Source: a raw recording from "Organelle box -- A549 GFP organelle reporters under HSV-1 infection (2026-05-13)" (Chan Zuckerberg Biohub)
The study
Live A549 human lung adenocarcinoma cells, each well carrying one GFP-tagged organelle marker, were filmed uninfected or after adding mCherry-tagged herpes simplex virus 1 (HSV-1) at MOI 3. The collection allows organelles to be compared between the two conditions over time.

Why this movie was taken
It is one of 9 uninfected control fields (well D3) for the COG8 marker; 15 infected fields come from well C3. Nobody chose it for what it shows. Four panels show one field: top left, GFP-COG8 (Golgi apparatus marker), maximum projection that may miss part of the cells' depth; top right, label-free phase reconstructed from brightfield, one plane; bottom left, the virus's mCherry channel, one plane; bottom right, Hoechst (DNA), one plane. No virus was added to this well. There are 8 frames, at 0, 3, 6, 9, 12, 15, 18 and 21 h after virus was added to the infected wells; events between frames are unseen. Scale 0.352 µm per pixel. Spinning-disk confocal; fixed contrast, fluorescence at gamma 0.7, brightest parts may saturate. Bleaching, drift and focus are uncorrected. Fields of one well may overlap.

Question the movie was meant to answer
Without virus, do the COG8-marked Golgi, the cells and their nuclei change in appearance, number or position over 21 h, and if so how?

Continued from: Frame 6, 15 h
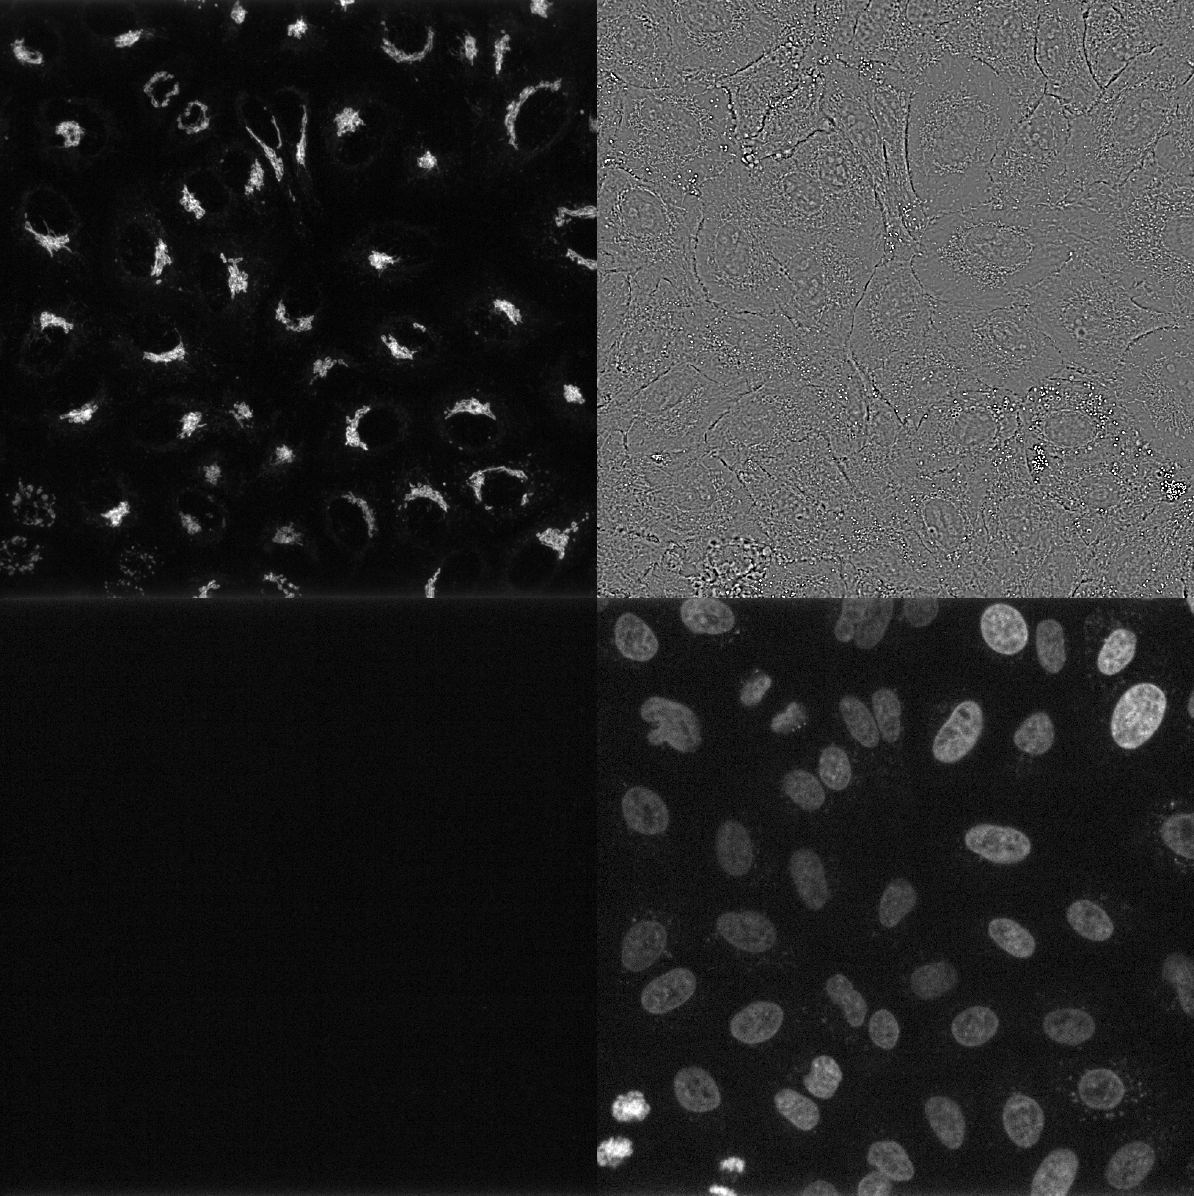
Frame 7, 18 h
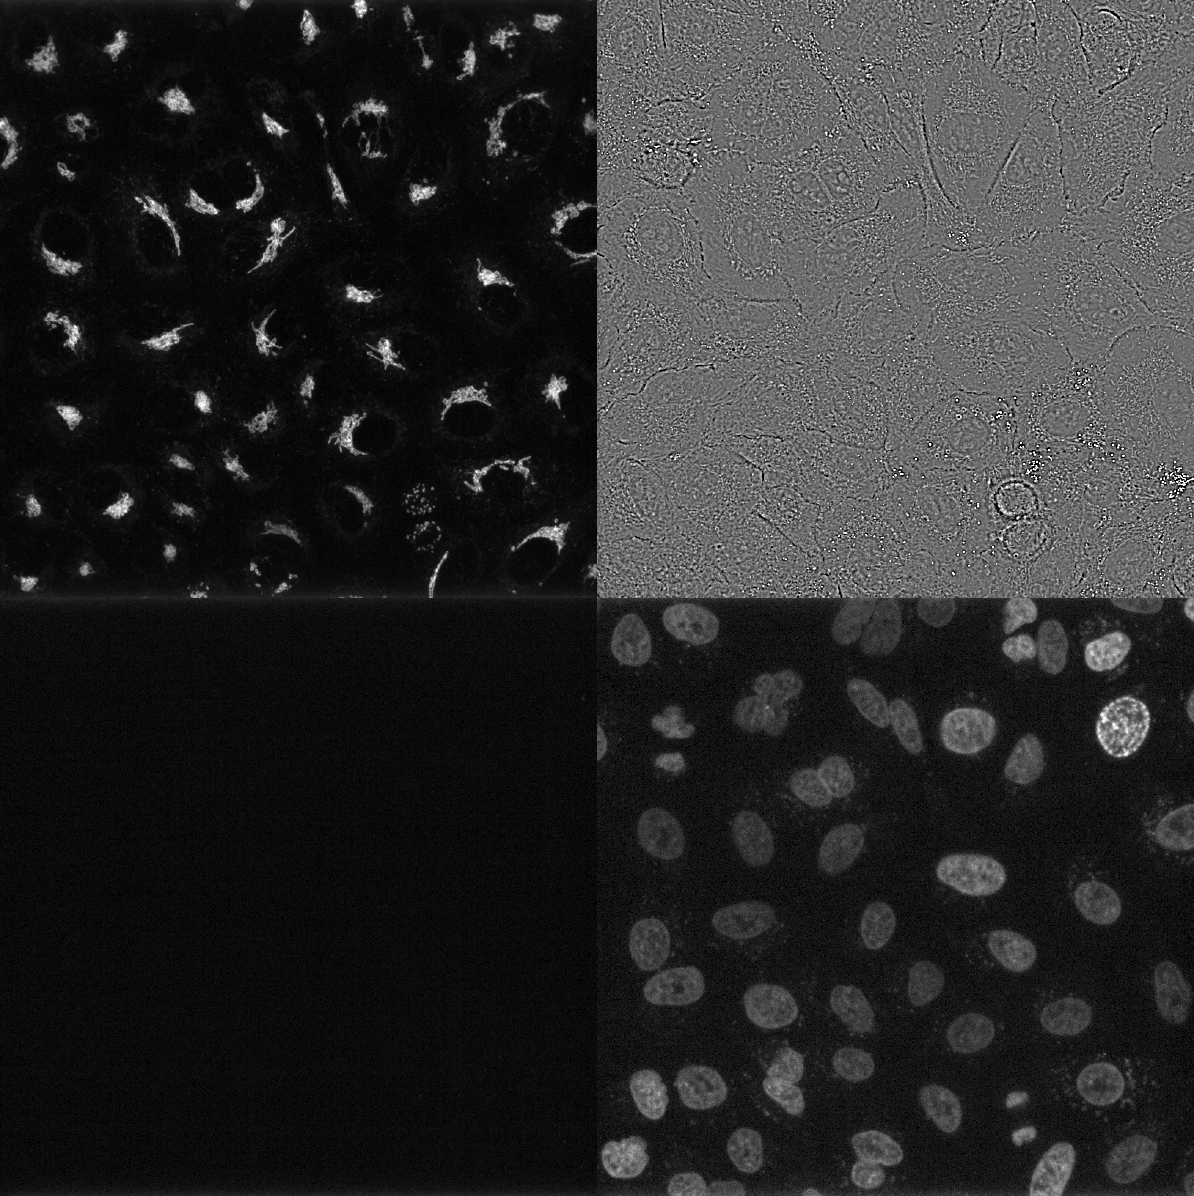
Division continues, and the cells now show its stages in sequence. The large upper-right cell is apparently in prophase: its nucleus has an intact outline but its chromatin has condensed into bright, coarse strands. Its COG8 ribbon is still essentially one crescent along the nucleus, thicker at one end and with only a few small pieces off it. Visible Golgi dispersal therefore comes after chromatin condensation begins here; the finer unlinking of stacks reported in G2 (PMC9263219) would be hard to resolve at this scale. At lower right, a cell that had a long crescent is in late telophase, with two rounded halves, compact chromatin and COG8 specks. The lower-left telophase cells have given daughters with gathered Golgi.

The deeply notched cell at upper left, whose Golgi was a compact cluster at 15 h, has apparently divided into two ragged, Hoechst-bright nuclei with COG8 already gathering. The neighbouring pair from 15 h now appears as one strongly lobed nuclear mass. The boundary seen between those daughters is gone, faint COG8 haze surrounds all the lobes, and the two rings have become one cluster among them. Cytokinesis has probably reversed, leaving one cell with joined Golgi, although overlapping daughters are not excluded. A bright nucleus at the upper edge has also become two lobed ones.

New daughters now pack more tightly into an already closed sheet, and Hoechst-positive specks surround more nuclei. mCherry remains absent.

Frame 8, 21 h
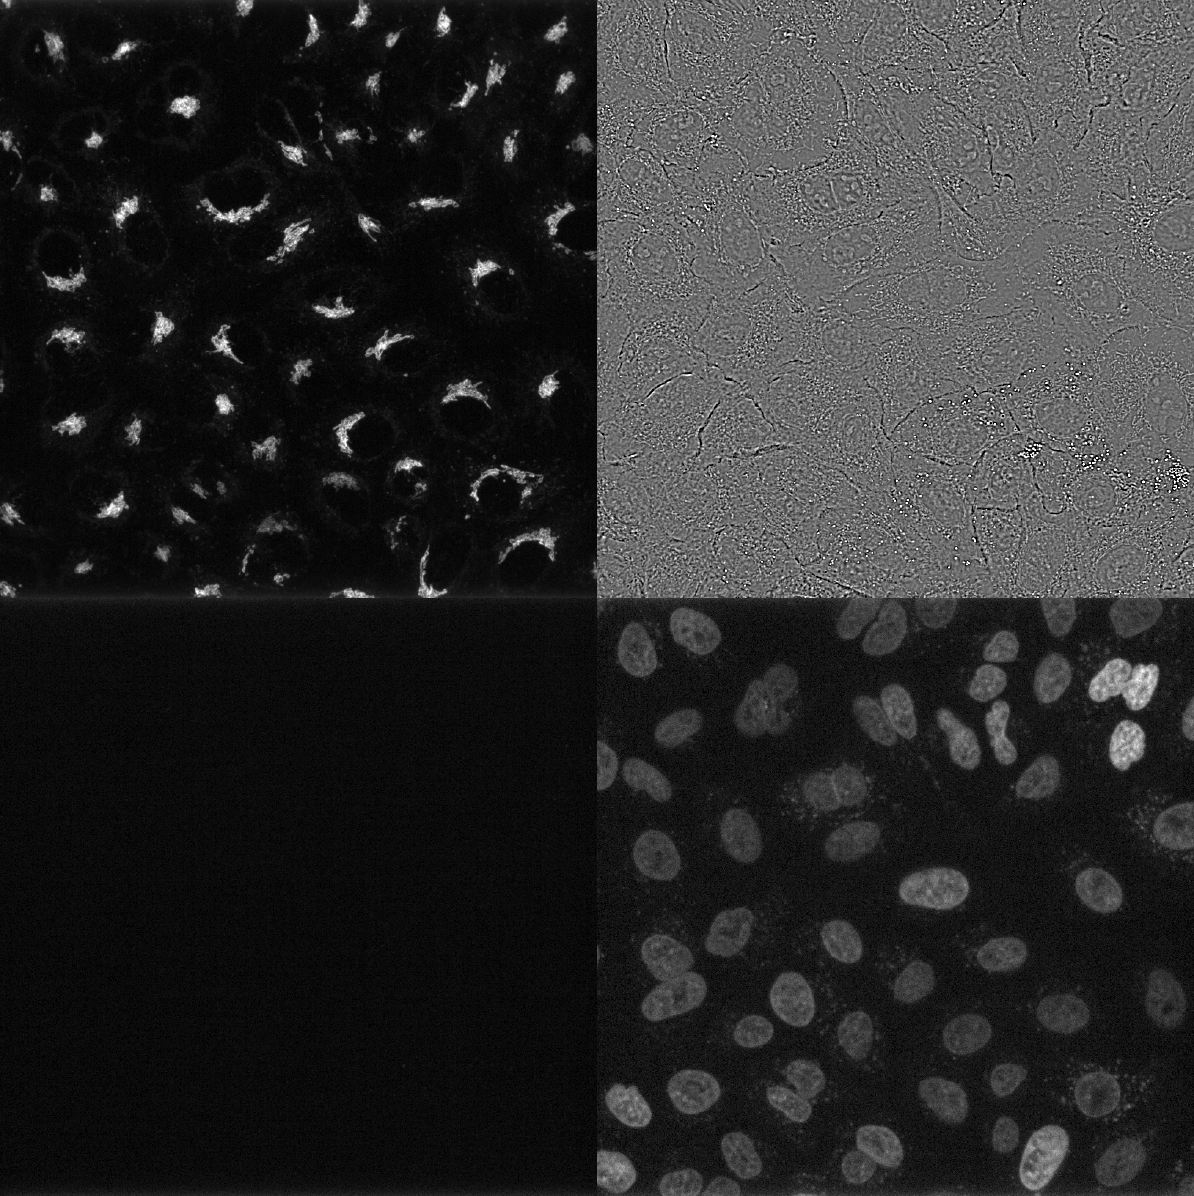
The divisions seen at 18 h have resolved, and no clear mitotic figure remains in the field. The prophase cell has evidently divided, since three bright interphase nuclei now occupy the place of it and its neighbour. The large nucleus in the upper middle has become two pinched ones, an unseen division; its compact Golgi of 15 h had opened into strands around the nucleus by 18 h. The lower-right telophase daughters have flattened and are gathering COG8 into a cluster and a loose ring.

The ragged daughters at upper left and the upper-edge pair now have smoother nuclei, so their raggedness was largely a temporary stage of nuclear rebuilding. The neighbouring lobed nuclei persist around one compact Golgi, however. Below them, two nuclei that were already touching at 18 h now share one broad COG8 crescent where two flanked them. The line between them in phase stays within their contact zone and faint COG8 haze encloses both, so this is probably a binucleate cell whose Golgi has joined.

Hoechst-positive specks are now widespread in the cytoplasm, at about ten times their early number. Over 21 h, uninfected cells crowd the field, clearly dispersing the Golgi only transiently at mitosis. mCherry remains absent.

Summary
In these uninfected A549 cells, the COG8-marked Golgi stays beside the nucleus in interphase, comes apart at mitosis and is rebuilt in the daughters. At 0 h the cells form islands with one-sided clusters, crescents or near-complete rings of Golgi, and about a fifth of the substrate is bare. By 3 h they are migrating into it, and each Golgi moves with its nucleus while changing shape. The first clear daughters appear at 6 h. The Golgi is in fine specks in a telophase cell at 9 h, and again in metaphase-like and telophase cells at 12 h, when division surges. The right-hand telophase cell has two spread daughters with gathered Golgi by 15 h, so rebuilding fits within 3 h; by then the sheet has closed. Microtubule transport probably regathers the stacks, as in other cells. At 18 h a prophase-like cell still has an almost continuous ribbon beside its condensing nucleus, so visible dispersal comes later. By 21 h the field is crowded and the Golgi mostly compact.

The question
Yes, without virus all three change. Nuclei in view rise from about 24 at 0 h to about 60 at 21 h, through division and some immigration. Cells move, fill the gaps by 15 h and then crowd; median nuclear area falls modestly, from about 230 to 200 µm². The Golgi follows its nucleus, shifts among ring, crescent and cluster, and disperses visibly only around mitosis (9, 12, 15 and 18 h, and probably in an edge cell at 6 h); no lasting dispersal appears. By contrast, one infected field imaged the same way ends with scattered COG8 specks and strong mCherry, which stays at background here. The movie answers this clearly for number, position and overall form. It answers only partly for timing and lineage, because 3 h gaps hide most divisions, and one Hoechst plane can miss chromosomes. One field cannot represent the whole well.

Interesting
First, two notched or knobbed mother nuclei appear to give abnormal outcomes. One pair, separated by a boundary at 15 h, is a lobed nuclear mass with a single Golgi from 18 h; another, separate at 12 h, touches by 18 h and shares one Golgi crescent at 21 h. Reversed cytokinesis could explain both, and overlapping daughters are not excluded. A third, deeply notched cell gives separate daughters, so notching does not dictate the outcome. Confidence is low to moderate; filming a membrane marker and H2B every 5 min would test it.

Second, several cells with encircling ribbons divide soon afterwards. In RPE1 cells the ribbon is compact in G1 and extends around the nucleus through S phase and G2 (PMC7290758), which fits; larger nuclei could also simply be wrapped. Confidence is moderate, because some long ribbons persist without division, and two cells with compact clusters at 15 h divided by 18 or 21 h. A FUCCI reporter with Golgi measurements would separate these.

Third, Hoechst-positive cytoplasmic specks are few through 12 h (about 25 to 50 detected, some around lower-right nuclei from the start), then rise to about 120, 210 and 290 at 15, 18 and 21 h. Two other, overlapping uninfected fields of this well show a similar rise; the one infected field examined did not. COG8 is no brighter at the specks than nearby, arguing against simple bleed-through from the Golgi. They could be dye in lysosomes, mitochondrial DNA, cytoplasmic DNA or contaminating mycoplasma; their identity is unknown. LysoTracker, mitochondrial and anti-DNA staining, mycoplasma PCR and a no-Hoechst control would help.

